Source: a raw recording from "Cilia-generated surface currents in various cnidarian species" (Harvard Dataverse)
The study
Live cnidarians of many groups, including corals, anemones, octocorals and jellyfish, were filmed after a concentrated suspension of fluorescent beads was applied, to trace any water movement along the body surface. There are usually three specimens or colonies per species, with no recorded treatments or controls.

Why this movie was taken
It is one recording in that survey, not chosen for what it shows. P. griseum is a sea pen, an octocoral with polyp-bearing leaves (general knowledge); no label identifies structures in the view, and orientation is unknown. Beads (63-75 µm per the archive) appear as pink, red or orange dots, enlarged by glow. Cilia are not labelled. The archive lists red fluorescence lighting, but it appears to be white light (inferred). Magnified colour-camera video, single view: 300 frames, 0.1001 s apart, covering 12.0 to 41.9 s of a 54 s video, an excerpt chosen for a steady view; one frame in 3 kept, shrunk 4.50x. Scale and time of bead application are not recorded. Beads can also move by sinking, leftover flow or the animal's own movements, and can stick in mucus; whole-view shifts and focus or brightness changes can come from the camera or operator.

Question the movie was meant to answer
Do beads near this animal's surface move, and if so where, in what direction and how consistently?

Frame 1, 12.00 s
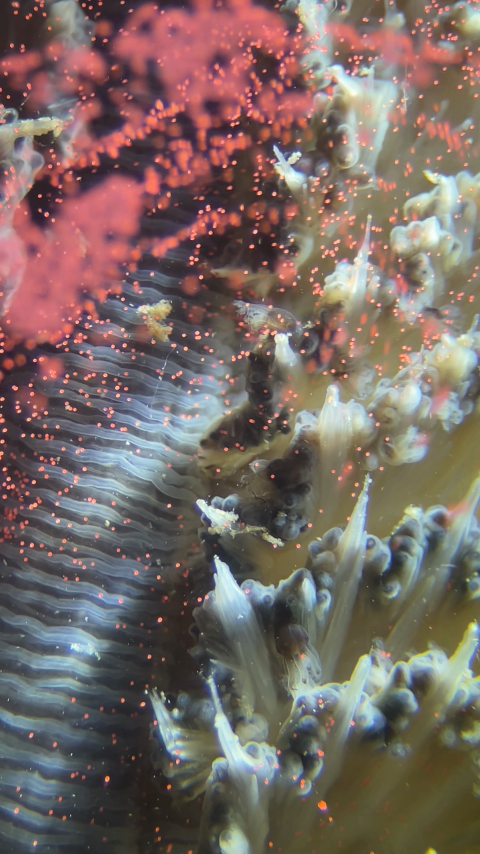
The sea pen is a colony of many polyps that share one fleshy body. The pointed, striated white spikes are probably bundles of sclerites (calcareous rods) stiffening the margins of the polyp leaves, and the dark, rounded lobes clustered between them are probably autozooids, the feeding polyps, largely withdrawn, since no open tentacle crowns are evident. One slender, translucent body with pale lengthwise stripes and a dark head, beside a lower leaf, is probably a partly extended polyp. The smooth tissue beside the leaves is thrown into close, parallel, wavy folds, perhaps the contracted wall of the rachis or a leaf face, though nothing labels it. In sea pens generally, siphonozooids are the small polyps that circulate water (PMC3146507), which can inflate the colony, and muscle contraction expels it. Cilia on the outer epithelium could also carry water and mucus, which is what the beads are meant to reveal here.

At this moment the colony has beads over much of its surface, most thickly at one end of the folded tissue. There, blurred, dense sheets lie outside the focal plane, while sharper single beads are scattered over the folds and among the leaf edges. Some beads form strings and clumps, perhaps held in mucus or simply left that way by application. One frame cannot show flow. Ciliary transport would predict sustained, locally consistent paths relative to the tissue; sinking, leftover flow or whole-colony movement must be separated from it.

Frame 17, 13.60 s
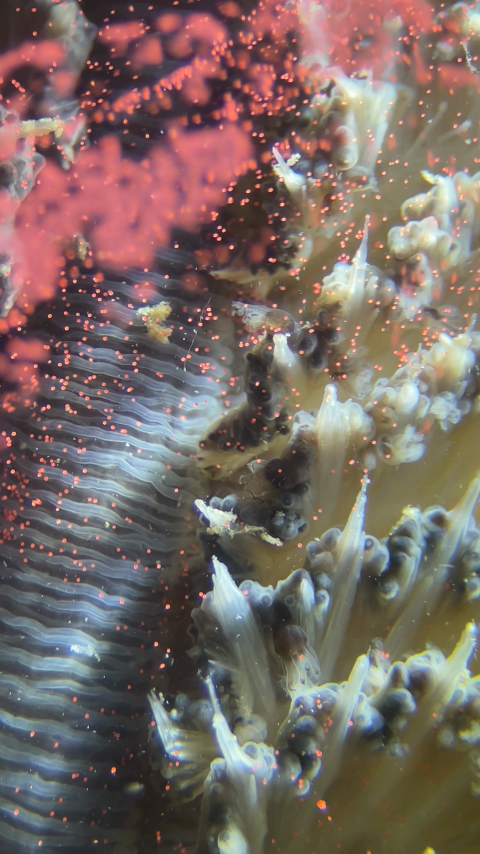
The colony holds nearly still while the water above it carries beads past. The sclerite spikes, withdrawn polyps and tissue folds shift by less than half a percent of the field's width, so neither muscle contraction nor inflation of the colony explains the transport. The large blurred bead sheet and its neighbouring strings slide obliquely across the folds, toward the upper leaf margins, covering about 22% of the field's width in 1.6 s (near 14% per second). The sheet largely keeps its outline and gaps, as a cohesive raft would, perhaps held by mucus or by the bead suspension itself.

Over the upper folds many sharper beads travel the same way, some nearly as fast as the sheet, while sharp beads lower on the folds and near the leaves barely move, so those are probably stuck or in slow water close to the epithelium. The sheets are therefore probably suspended above the colony or floating on the water surface, not lying on tissue. Their drift fits leftover flow or a surface current at least as well as ciliary pumping, and does not yet show epithelial transport.

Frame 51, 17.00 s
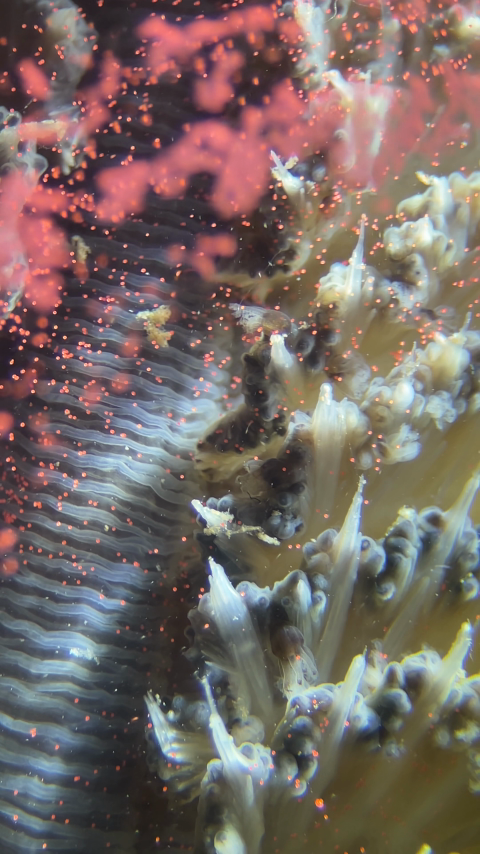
The water above the colony keeps streaming from the folded tissue toward the leaf margins, but its heading is turning and its pace begins to ease. Recognisable parts of the blurred rafts travel about 43% of the field's width in 3.4 s, at close to 13% per second. They start out slanting toward the upper leaves and swing round to run more nearly straight across the folds. The raft then passes in front of the leaf spikes without visibly bending around them, and another dense patch follows behind.

The polyps stay withdrawn, but the tissue is not perfectly still: since 12.00 s the leaf spikes have slipped about 1% of the field's width toward the folded wall, while the wall and the scrap on it have crept about 1% toward the lower leaves. These shifts differ in direction, so slow deformation or tilting may already be under way, though it is far too small to drive the transport.

This strengthens the view that the rafts lie well above the epithelium, in a broad current or on the water surface. Cilia could contribute, but nothing ties this flow to a particular tissue, and a turning, slowing stream fits leftover circulation. Near the leaf bases, a bright bead keeps its place beside the polyps, so it is probably stuck. Sharper beads over the upper folds drift with the raft, so sharp focus alone does not mean a bead is held on tissue.

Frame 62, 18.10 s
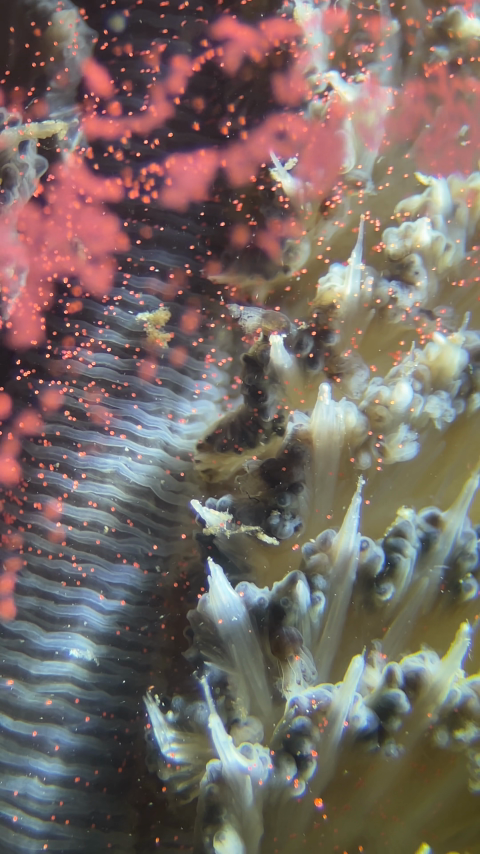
The colony stays almost still beneath a continuing current that probably lies well above its epithelium. Polyps remain withdrawn, and spikes and folds shift only about 0.3% of the field's width or less, so muscular pumping by the colony still has no visible part in the transport. The blurred raft advances by about 11-12% of the field's width in 1.1 s, roughly 10% per second, clearly slower than the 13-14% per second seen earlier, and its path has swung closer to straight across the folds. It passes a stationary scrap of material on the folds without dragging it along, which fits an overhead course.

Some sharper beads over the folds creep the same way, but more slowly than the raft, while beads on the lower folds and beside the polyps hardly move. Such a gradient is expected where water slows by friction near a surface, with some beads perhaps held by mucus. Strong ciliary driving would be expected to speed up water close to tissue, so this pattern favours an external or leftover current, although weak ciliary flow remains possible.

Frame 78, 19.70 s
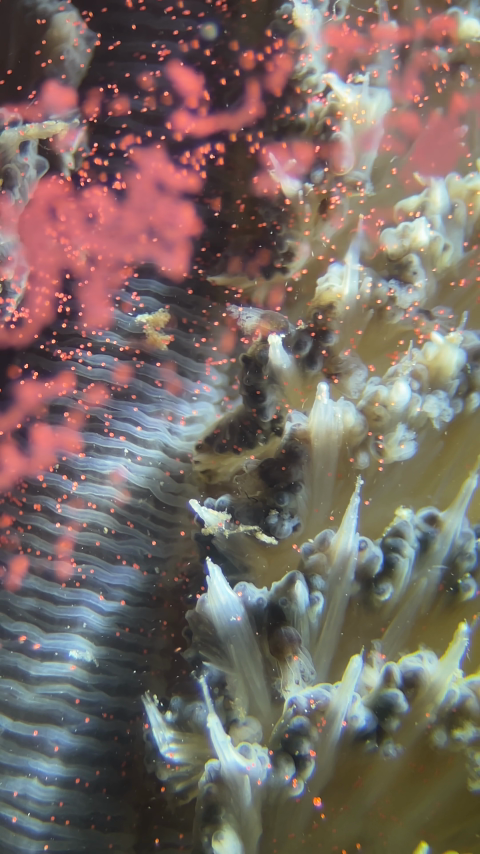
The colony still shows no contraction or polyp opening, while the bead-laden water above it keeps sliding toward the leaf margins. The leading lobe of the blurred raft moves about 15% of the field's width in 1.6 s, evenly within this interval. That is somewhat slower than the earliest estimate of roughly a quarter in the same time. Although those estimates followed different parts of the bead sheet, the decline hints at leftover flow running down.

Layering is clearer now: a loose ring of sharper beads ahead of the raft goes the same way at about two-thirds of its pace, so the raft catches it up, while the scrap on the folds stays put. Blurred strings over the lower folds also advance more slowly than the main raft. This shear supports friction slowing water nearer the colony rather than cilia driving it from below, though bead heights are only inferred from focus and weak ciliary transport could be masked.

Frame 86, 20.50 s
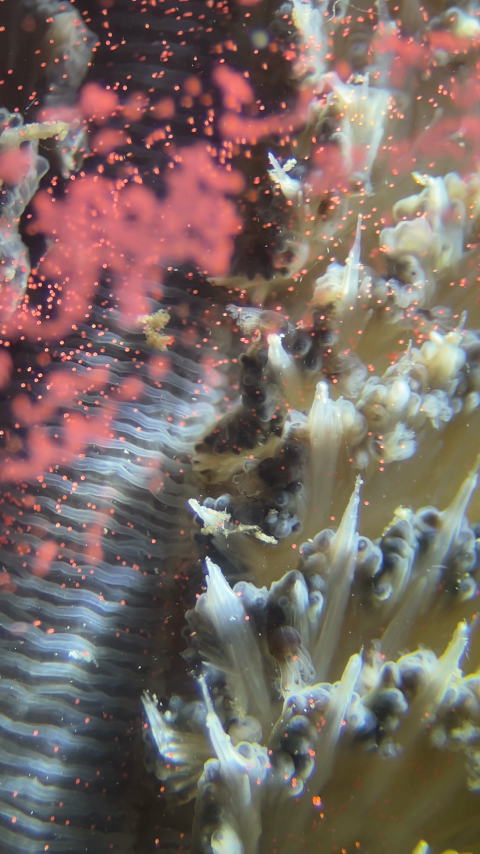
The colony remains still under a current that moves at different speeds and in different directions. Its folds, polyps and spikes hold position. The blurred raft uncovers an unmoved white spike tip and, at its trailing edge, unmoved tissue, which again places the raft above the epithelium. It advances about 8% of the field's width in 0.8 s, close to its recent pace, so the slowing I suggested earlier has not continued here.

A sharper string of beads seen within the raft's outline creeps the same way at only about a third of its speed, supporting shear between water layers rather than one moving sheet. Paths also differ from place to place: the main raft travels almost straight toward the leaves, while strings over the lower folds slant toward it. That suggests a broad, curving or converging flow, probably shaped by leftover circulation or the colony's relief. Inflow drawn by siphonozooids could also bend paths, but no beads visibly converge on a pore.

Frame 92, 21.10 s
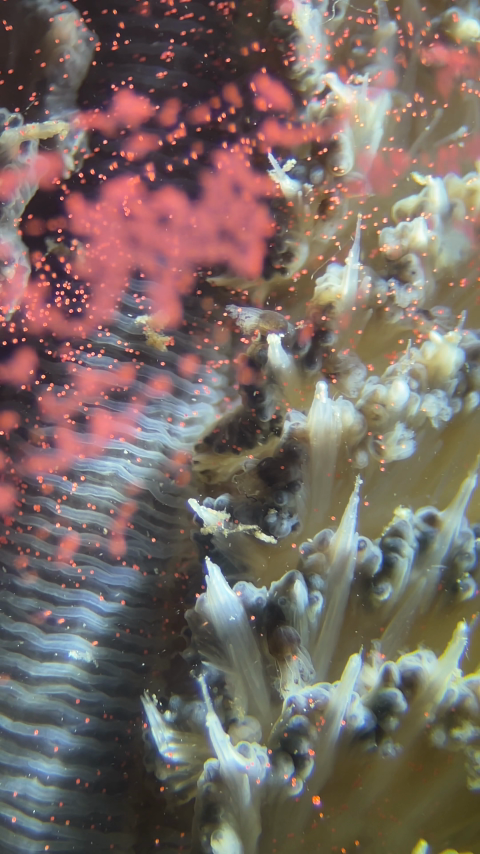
The sea pen remains quiescent, and the current above it holds its recent pace. The raft advances about 6% of the field's width in 0.6 s with no pulses, keeping its lobes and internal gap. Rhythmic muscular pumping would be expected to make it surge, and the polyps and spikes hold still. The pace has been near 10% per second since about 18 s, yet it was about 14% per second at 13 s, so the current has lost roughly a third of its speed in steps too gradual to see from one moment to the next. Leftover flow decaying slowly fits this better than a truly steady circulation. Its heading has also kept turning and now tips very slightly toward the lower leaves.

The raft's trailing tongue now veils the scrap on the folds without shifting it. A sharp bead cluster near the raft's rear moves at about three-quarters of its speed, yet a sharp string within its outline manages only about a third. Focus is therefore a coarse guide to height, but the spread still suggests several sheared layers. Beads beside the lower polyps stay put, so transport along the epithelium remains undemonstrated; slow ciliary flow could be hidden beneath.

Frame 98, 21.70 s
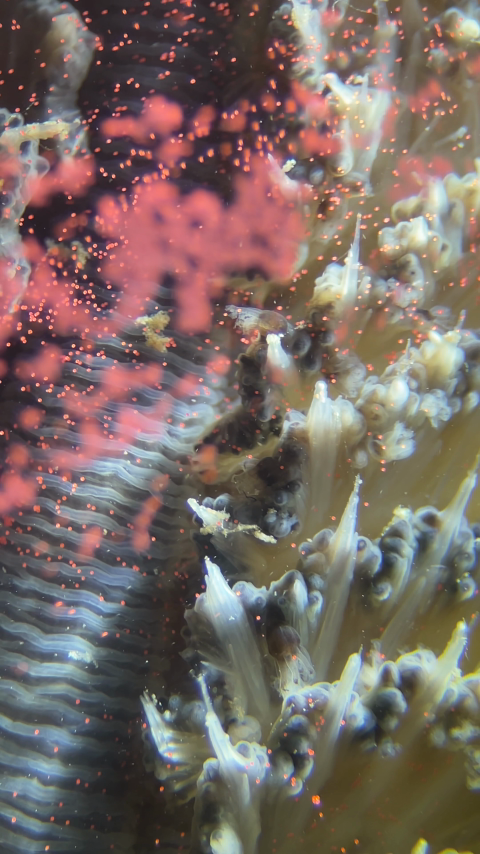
The colony stays quiescent while the current carries beads from the folds toward the leaf margins at an even pace. The blurred raft advances about 6% of the field's width in 0.6 s, close to its recent speed, and its trailing tongue slips off the scrap, which has not moved. The raft's front now veils a white leaf spike without bending it or being deflected, as expected if it passes above.

Blurred strings over the lower folds travel at roughly four-fifths of the raft's pace, and one blurred bead crosses the withdrawn polyps without being captured or turned. The raft drifts slightly toward the lower folds while some strings there slant toward the raft, so the mild convergence persists, yet nothing ends at a pore. Sharper beads just beside the raft again lag well behind it, supporting sheared layers. Beads held beside the lower polyps still show no resolvable transport along the epithelium, so leftover or external circulation remains the likelier driver, with weak ciliary flow untested.

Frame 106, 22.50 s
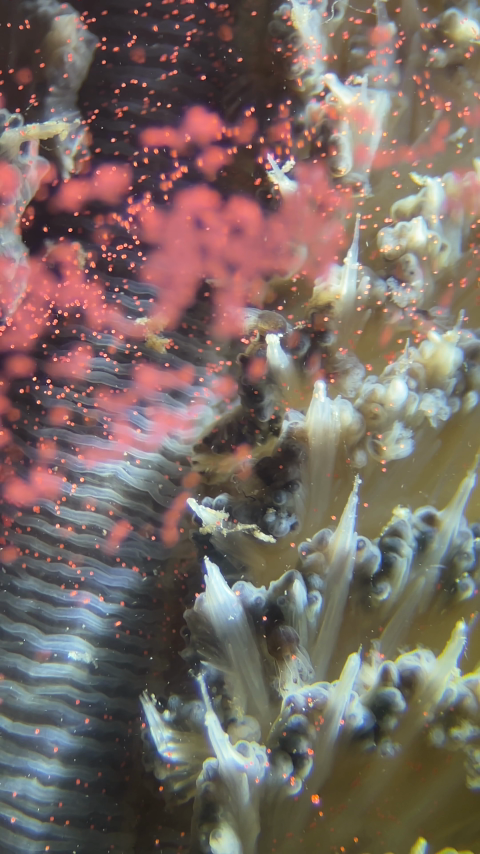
The colony remains quiescent while the current above it continues without surges, so transport still has no visible link to polyp opening or muscular contraction. The main raft advances about 8% of the field's width in 0.8 s, matching its recent pace, and keeps its lobes and gaps. Its front reaches another leaf spike while its upper edge uncovers more of a white spike that has not moved, and a trailing limb now partly veils the stationary scrap.

Sharp beads exposed behind the raft barely advance as it pulls away, the clearest contrast here between fast and slow layers. They could be in slower water near the epithelium or held in mucus. Blurred strings over the lower folds move at about three-quarters of the raft's pace and still angle slightly toward it, but no beads gather at a pore. Steady external or leftover circulation therefore remains likelier than siphonozooid pumping, although weak ciliary flow near the tissue is not excluded.

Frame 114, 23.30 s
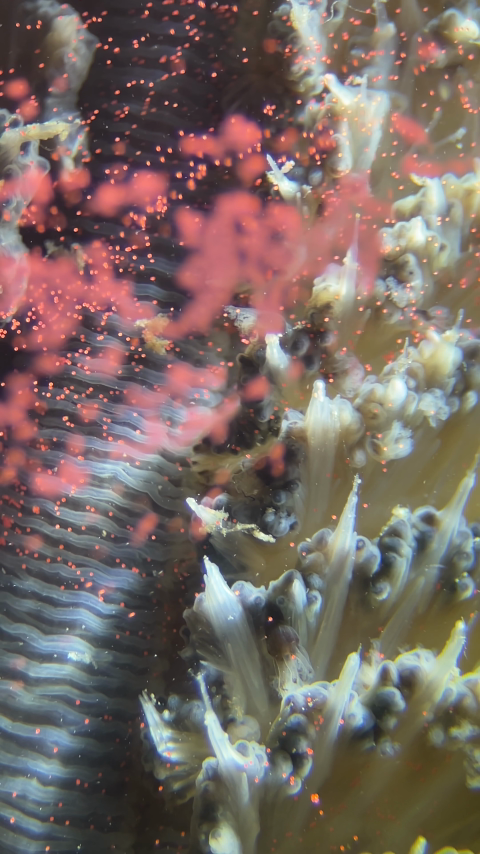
The sea pen stays largely quiescent, with its polyps withdrawn, while the current above it carries beads on without surges. The raft's body advances about 6-7% of the field's width in 0.8 s, near 8% per second and slightly slower than before, and veils more of the next leaf spike. The tissue shows almost no change over this short step, but the scrap on the folds has by now crept nearly 3% of the field's width toward the lower leaves since 12.00 s, so the wall is moving, very slowly.

The raft is no longer moving quite as one piece. Its trailing tongue covers only about half the body's distance and slants toward the lower folds, stretching away from the scrap. The tongue probably hangs in slower water, so the raft may be loosely held and deformable, less rigid than I implied at 13.60 s.

Sharper bead clusters behind the raft keep roughly three-quarters of its pace, while single beads on the folds barely move. Strings over the lower folds still angle toward the raft without ending at a pore. Layered external or leftover flow remains the likelier driver, with slow ciliary transport at the epithelium unresolved.

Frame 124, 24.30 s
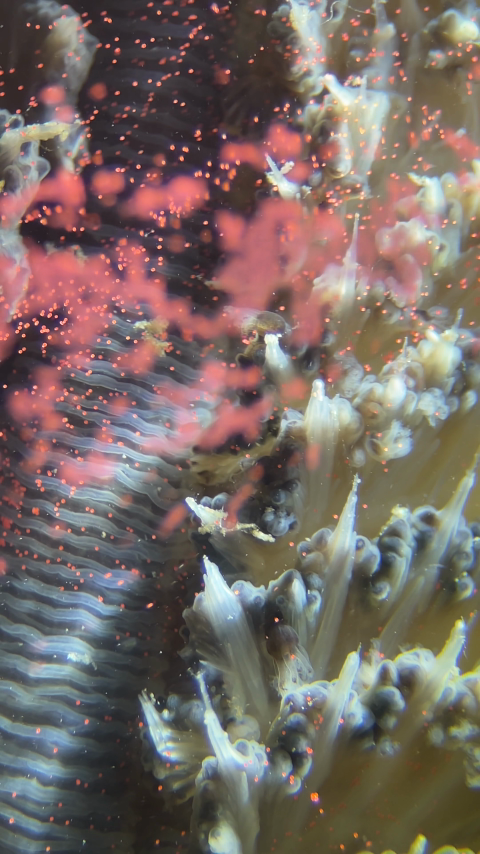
The colony makes no visible contribution to the transport: its polyps stay withdrawn, and its spikes, folds and attached scrap shift by less than half a percent of the field's width while the water above carries beads toward the leaf margins. The main raft advances about 6.5-7% of the field's width in 1.0 s, without surges. That is slower than the roughly 8% per second of the previous step and about half the pace at 13 s, so leftover flow running down is now the simplest reading.

As the raft moves on, it uncovers a translucent, rounded lobe beside a white leaf tip. I see no clear expansion, so this is unveiling, not a polyp opening. The next dense patch closes in behind, and its leading limb meets the raft's thin trailing tongue near the scrap. Unequal drift could join the sheets this way without any pull from the tissue.

A sharp bead cluster covers about 60% of the raft's distance, while beads beside the lower polyps remain held. Layered external or leftover flow still fits best; weak ciliary flow is untested.

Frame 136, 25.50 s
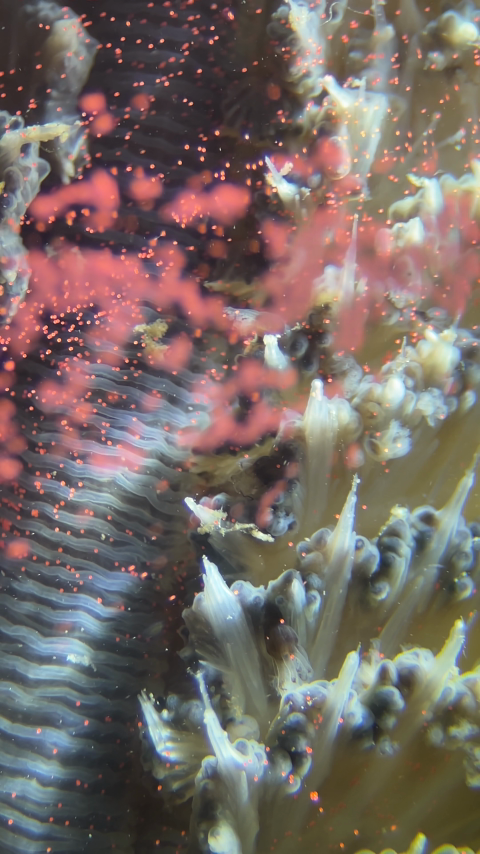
The overlying current keeps carrying beads toward the leaf margins, now more slowly, while the colony shows no pumping. The main raft advances about 7-8% of the field's width in 1.2 s without surges, near 6% per second, against about 7% in the previous step and 14% at the start. The decline appears at every height I can follow. Leftover flow losing momentum would explain this more simply than colony pumping.

The tissue itself is starting to creep more noticeably: the scrap on the folds moves about 0.7% of the field's width toward the lower leaves, while the leaf spikes move less. This is far too slow to carry the beads.

A blurred double clump on the far side of the raft slides over a sharp bead cluster, which covers only about half to two-thirds as much distance, again supporting sheared layers. The departing raft exposes a dark, rounded lobe beside a white leaf tip, probably a withdrawn polyp, with no sign of opening. Beads beside the lower polyps remain held, so epithelial ciliary transport is neither shown nor excluded.

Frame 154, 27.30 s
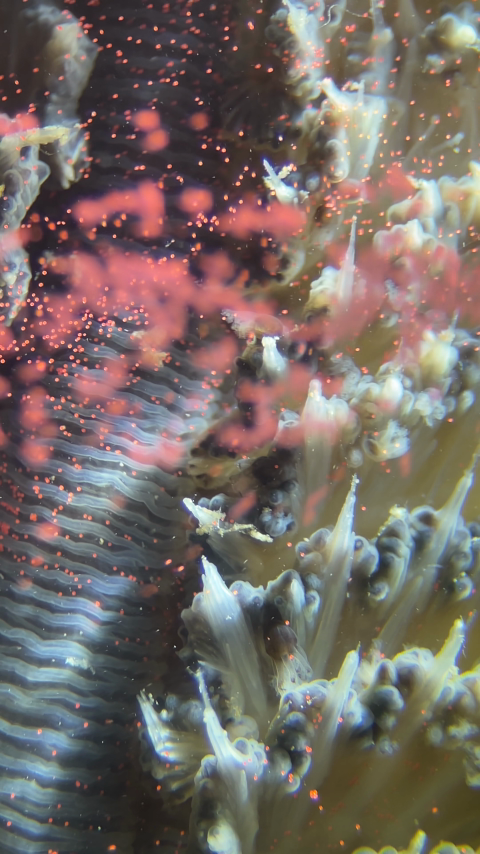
The current above the colony is now at its slowest so far, which favours leftover momentum running down over active pumping. The blurred arch of beads and the nearby dense patch advance about 9% of the field's width in 1.8 s, evenly and without surges. That is roughly 5% per second; the faster double clump manages about 6% per second, so height explains part of the spread but not the slowing.

Beneath it the folded wall creeps. The scrap on the folds, veiled for now by the dense patch, shifts about 1.4% of the field's width toward the lower folds, some two to three times as far as the nearby leaf spikes. The raft is not dragging it, because the scrap runs across the raft's path and wall markers away from the raft move the same way. Slow shortening or bending of the wall, or a tilt of the whole colony, would fit.

Sharp beads beneath the arch cover about half its distance or less, so the sheared layers persist. Over the lower folds, a blurred bead still slants toward the rafts, but none visibly ends at a pore. The polyps stay withdrawn, and the bright bead beside the lower ones stays held. Any steady ciliary contribution should become easier to recognise if the overlying flow fades further; none stands out yet.

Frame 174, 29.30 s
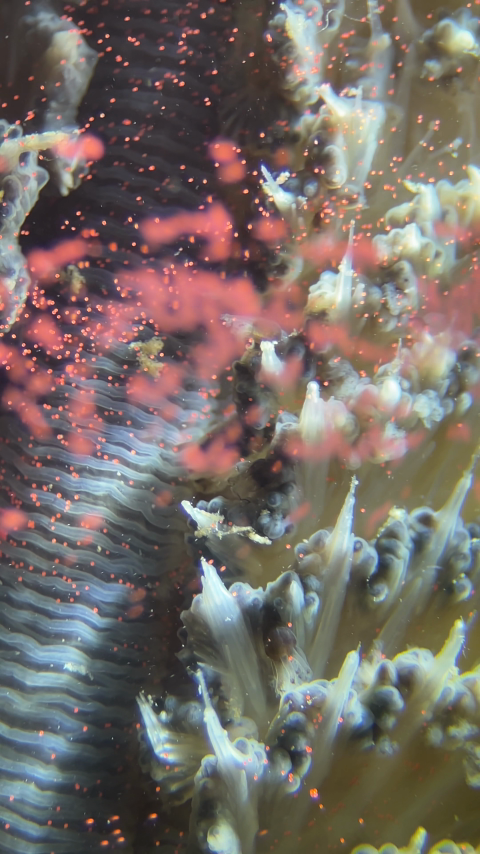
The folded wall is now clearly moving: the scrap on it shifts about 2.4% of the field's width toward the lower folds in 2.0 s, roughly twice as fast as just before, and the upper leaf tips follow by a little over 1%, while the lowest spikes and the held bead hardly move. The wall is probably shortening or bending, or the colony is tilting; no polyp opens.

The water above recovers some speed at the same time, so the flow is not simply running down. The blurred arch of beads advances about 14% of the field's width in 2.0 s and the double clump about 16%, roughly 7-8% per second, starting more slowly and then holding steady; lower layers gain less. Fluctuating circulation or sloshing fits. The wall's movement, at about 1% per second and in a different direction, is too slow to push the water directly, though it coincides with the change.

Convergence is clearer: the arch and double clump slant toward the lower folds, while a blurred bead over those folds angles the opposite way at about two-thirds of the arch's pace. Water drawn inward this way must speed up or sink, but no beads visibly end at a pore, so siphonozooid intake remains speculative. A small pale fleck below the arch moves at only about a third of its pace, and the bead beside the lower polyps stays held, giving no evidence for fast ciliary transport near the tissue.

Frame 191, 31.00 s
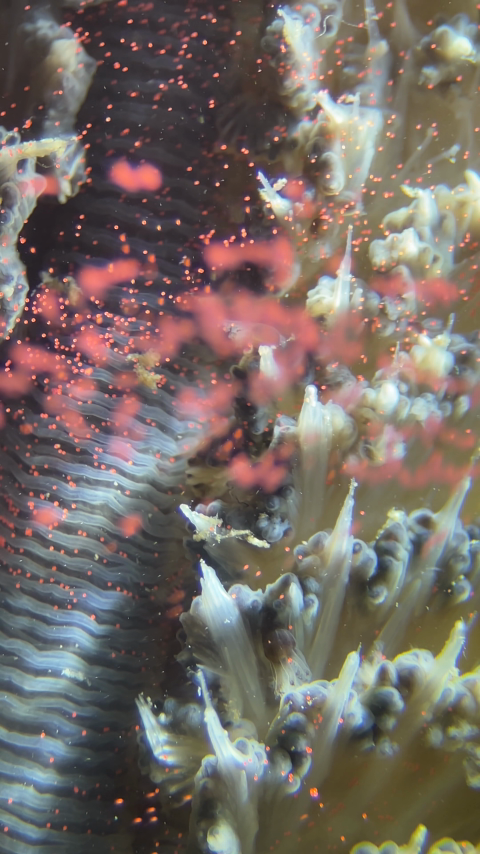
The folded wall keeps creeping, slightly faster still. Both scraps attached to it shift together toward the lower folds, the clearer one by about 2.2% of the field's width in 1.7 s, roughly twice as far as the nearby leaf spikes, while the lowest spikes and held beads hardly move. Since 12.00 s that scrap has travelled about 10% of the field's width, and its distance to the held bead has shrunk by about a tenth. This suggests slow local shortening or deflation of the wall, probably muscular, although a tilt of colony or camera acting on tissue at different depths could mimic it.

This movement cannot drive the overlying current, which runs largely across it and faster. The arch and double clump advance about 11-12% of the field's width in 1.7 s without surges, close to the recovered pace. Blurred beads over the lower folds cover only about 8%, so the sheared, converging pattern persists. At the lower end of the wall, a handful of sharper beads now drift across toward the leaves at about 4-5% per second, angled toward the upper leaves, past beads that stay held; the current therefore reaches this end too. No polyp visibly opens, and fast ciliary transport at the epithelium remains unsupported.

